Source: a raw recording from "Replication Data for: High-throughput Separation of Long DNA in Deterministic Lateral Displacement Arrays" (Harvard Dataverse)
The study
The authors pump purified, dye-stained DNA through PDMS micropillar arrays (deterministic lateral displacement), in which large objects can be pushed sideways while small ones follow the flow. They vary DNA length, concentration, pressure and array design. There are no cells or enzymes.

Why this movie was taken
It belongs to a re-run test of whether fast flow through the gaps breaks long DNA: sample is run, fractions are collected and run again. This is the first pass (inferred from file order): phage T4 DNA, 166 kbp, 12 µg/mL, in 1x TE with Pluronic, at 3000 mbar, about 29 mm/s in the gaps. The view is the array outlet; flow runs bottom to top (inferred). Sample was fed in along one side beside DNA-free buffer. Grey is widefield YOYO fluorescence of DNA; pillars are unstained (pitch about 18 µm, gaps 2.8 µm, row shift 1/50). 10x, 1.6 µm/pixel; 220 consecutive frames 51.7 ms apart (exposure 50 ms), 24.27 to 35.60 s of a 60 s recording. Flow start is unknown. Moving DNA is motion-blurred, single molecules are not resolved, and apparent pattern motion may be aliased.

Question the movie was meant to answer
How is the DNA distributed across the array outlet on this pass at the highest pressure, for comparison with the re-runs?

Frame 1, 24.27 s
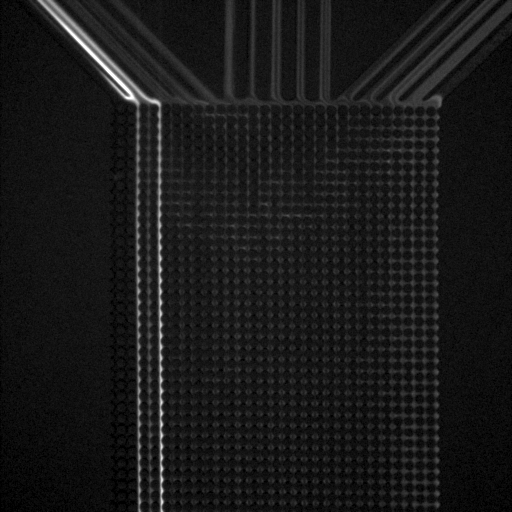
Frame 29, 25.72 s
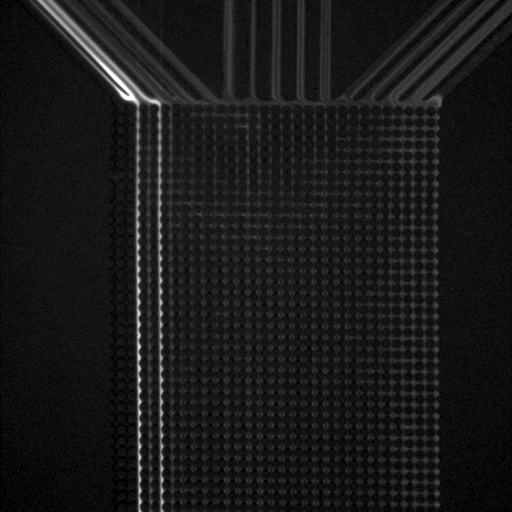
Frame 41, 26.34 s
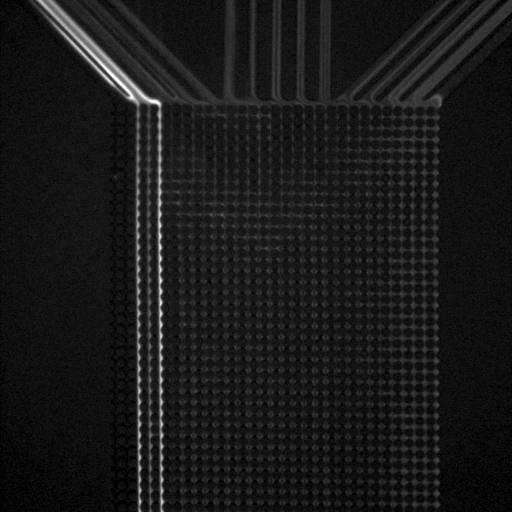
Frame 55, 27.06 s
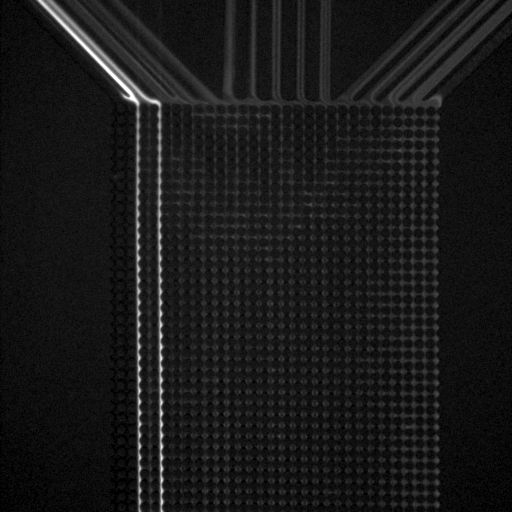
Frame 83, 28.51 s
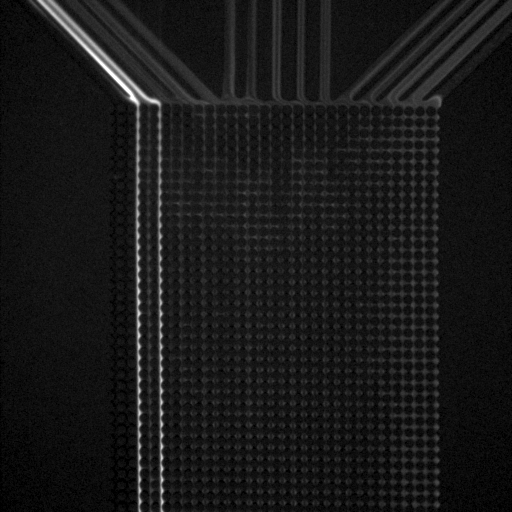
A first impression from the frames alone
Displaced DNA occupies two lanes two pitches apart and underfills the lane between them. Seen: two narrow DNA-rich streams keep their lanes for the whole recording, with a weaker lane between them. That lane is sometimes almost empty and sometimes clear, but it does not take over. Established: simple bump sorting predicts one band, or neighbouring lanes filled according to feed width and molecule size, with no preference for alternate lanes. Inference: the split is set upstream. Stretched T4 coils may push one another or the flow out of the shared lane. The displaced DNA may instead be two populations (for example intact and shorter or entangled) that arrived on neighbouring but distinct paths, or a pillar defect upstream may divide one band.

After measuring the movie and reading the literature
Two bright DNA lanes flank a weak lane
In one run of a DNA-sorting chip, the pushed-aside DNA leaves in two bright lanes with a dimmer lane between them; the division was made upstream, out of view, and its cause is untested.

What cannot be said comes first: the cause is untested. The inlet and upstream array were not imaged, no bead or dilute-DNA control in this chip was available, the streams were not sized, and no second first-pass movie exists among those offered.

What is seen is firm. In this one recording, displaced T4 DNA leaves near the collecting wall in two bright gaps two pillar pitches apart, with a weaker gap between. Averaged along the lane, the middle is below the mean of its neighbours in 220 of 220 frames and below half of it in 199. Its median is about 0.28 of theirs; other gamma assumptions give means of 0.21 to 0.37. The contrast weakened late in the excerpt, from 0.24 to 0.39. Saturation and halo do not account for it. It is present in single frames, so averaging did not create it, although each exposure blurs fast events and only 11 of 60 seconds were available.

The ratio is flat over twenty slices along the lane, so the division was probably made upstream. Two further lanes beside the wall are almost empty of DNA.

The middle lane exchanges signal with its neighbours. Raw traces suggest the inner lane only, but after detrending the outer lane anticorrelates as well, and the inner lane anticorrelates with the next lane in. Part of this may come from the background estimate that adjacent lanes share. The outer lane also rose while the middle rose. These results count against my simple picture of one boundary moving between the middle and inner lanes.

I still put an upstream obstruction or pillar defect first, at about 40%. In both re-runs, stationary bright matter sits in the two wall-side lanes, so this side of the array collects material. Against it, no obstruction is visible here, an automated search found none in the wall lanes, and the chip may differ. An uneven feed follows, at about 25%: outlet fingers are spaced at roughly two lanes, and the weak lanes hint at a 4% alternation that too few lanes can establish. Two DNA populations, chance filling and mutual exclusion of stretched coils remain.

Neither re-run repeats the pattern, but neither has a narrow displaced stream, so they test it poorly. The nearest paper is the source itself, which reports wandering concentrated T4 streams and an additional peak for concentrated lambda DNA. Its Figure S3, unavailable here, probably plots this outlet. What remains new is a single-lane deficit in one movie, and its interest is low.

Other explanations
A. Discrete feed or feed boundary upstream, about 25%. For: outlet fingers are about 23-24 px apart (approximate reading), near the 22 px O-I spacing. In the weak lanes the time-mean hints at alternation of only about ±4% (high-passed lag 1 -0.28, lag 2 +0.26; few lanes, lag 1 is biased negative by the filter). Against: inlet not seen; temporal correlations of weak lanes show no alternation (-0.01, 0.04, 0.02).
B. Two DNA populations on different paths, about 13%. For: the source notes an additional peak for semidilute lambda DNA. Against: one nominal length; streams similarly bright (I/O about 1.13) and each one lane wide. DNA sizes untested.
C. Collective or viscoelastic exclusion, about 8%. For: detrended anticorrelation of M with both neighbours; the source reports unstable concentrated T4 streams. Against: 0 of 2 re-runs and none of the weak lanes alternate strongly; I also anticorrelates with L4, so the trade is not specific to M; shared background may contribute.
D. Chance uneven filling, about 12%: one triplet cannot establish a rule.
E. Optical or processing artefact making the whole pattern, about 2%. Against: saturation negligible; M ranges from 29 to 237 (CV 0.37) while O and I have CV 0.16-0.17, so M is not their halo; the deficit survives three gamma assumptions.

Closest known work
Nearest: PMC9611613 (source, opened in part): same array and T4 DNA; unstable lateral position and density of concentrated streams, and an additional peak for lambda DNA. Left as new: only the single-lane deficit, in one movie.
PMC10893274 (opened, passages): DNA-poor stagnant zones and stable flow regions recurring at the same places in a disordered pillar array. Same: persistent location-specific DNA-poor zones. Differs: disordered, no sorting.
PMC10603618 (opened, passages): viscoelastic DNA waves and pillar symmetry. Differs: device-scale waves, not fixed lanes.
PMC11506467 (opened, passages): array walls disturb paths near boundaries. Differs: cells, 50 um gaps.
PMC5827740 (search result only, not opened): viscoelastic fluid changes critical size.

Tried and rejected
Saturation or halo as cause. A split within the view: flat ratio over 20 slices. My earlier statement that the middle lane trades only with the inner lane: detrending shows O-M exchange too. Matching stuck spots between movies: 005 and 017 have stuck signal about 71-77 px below the array top, where the main movie has its faint spot, but the search finds nothing significant in the main movie and 005's clog is long, so no shared defect is claimed. Averaging or excerpting: the pattern is in single frames and every frame, but only 11.3 s of 60 s was available, contrast is fixed with unknown black level, and each 50 ms exposure averages DNA crossing much or all of the view, so faster lane switching would be hidden and top and bottom are not independent. Literature searches gave no match.

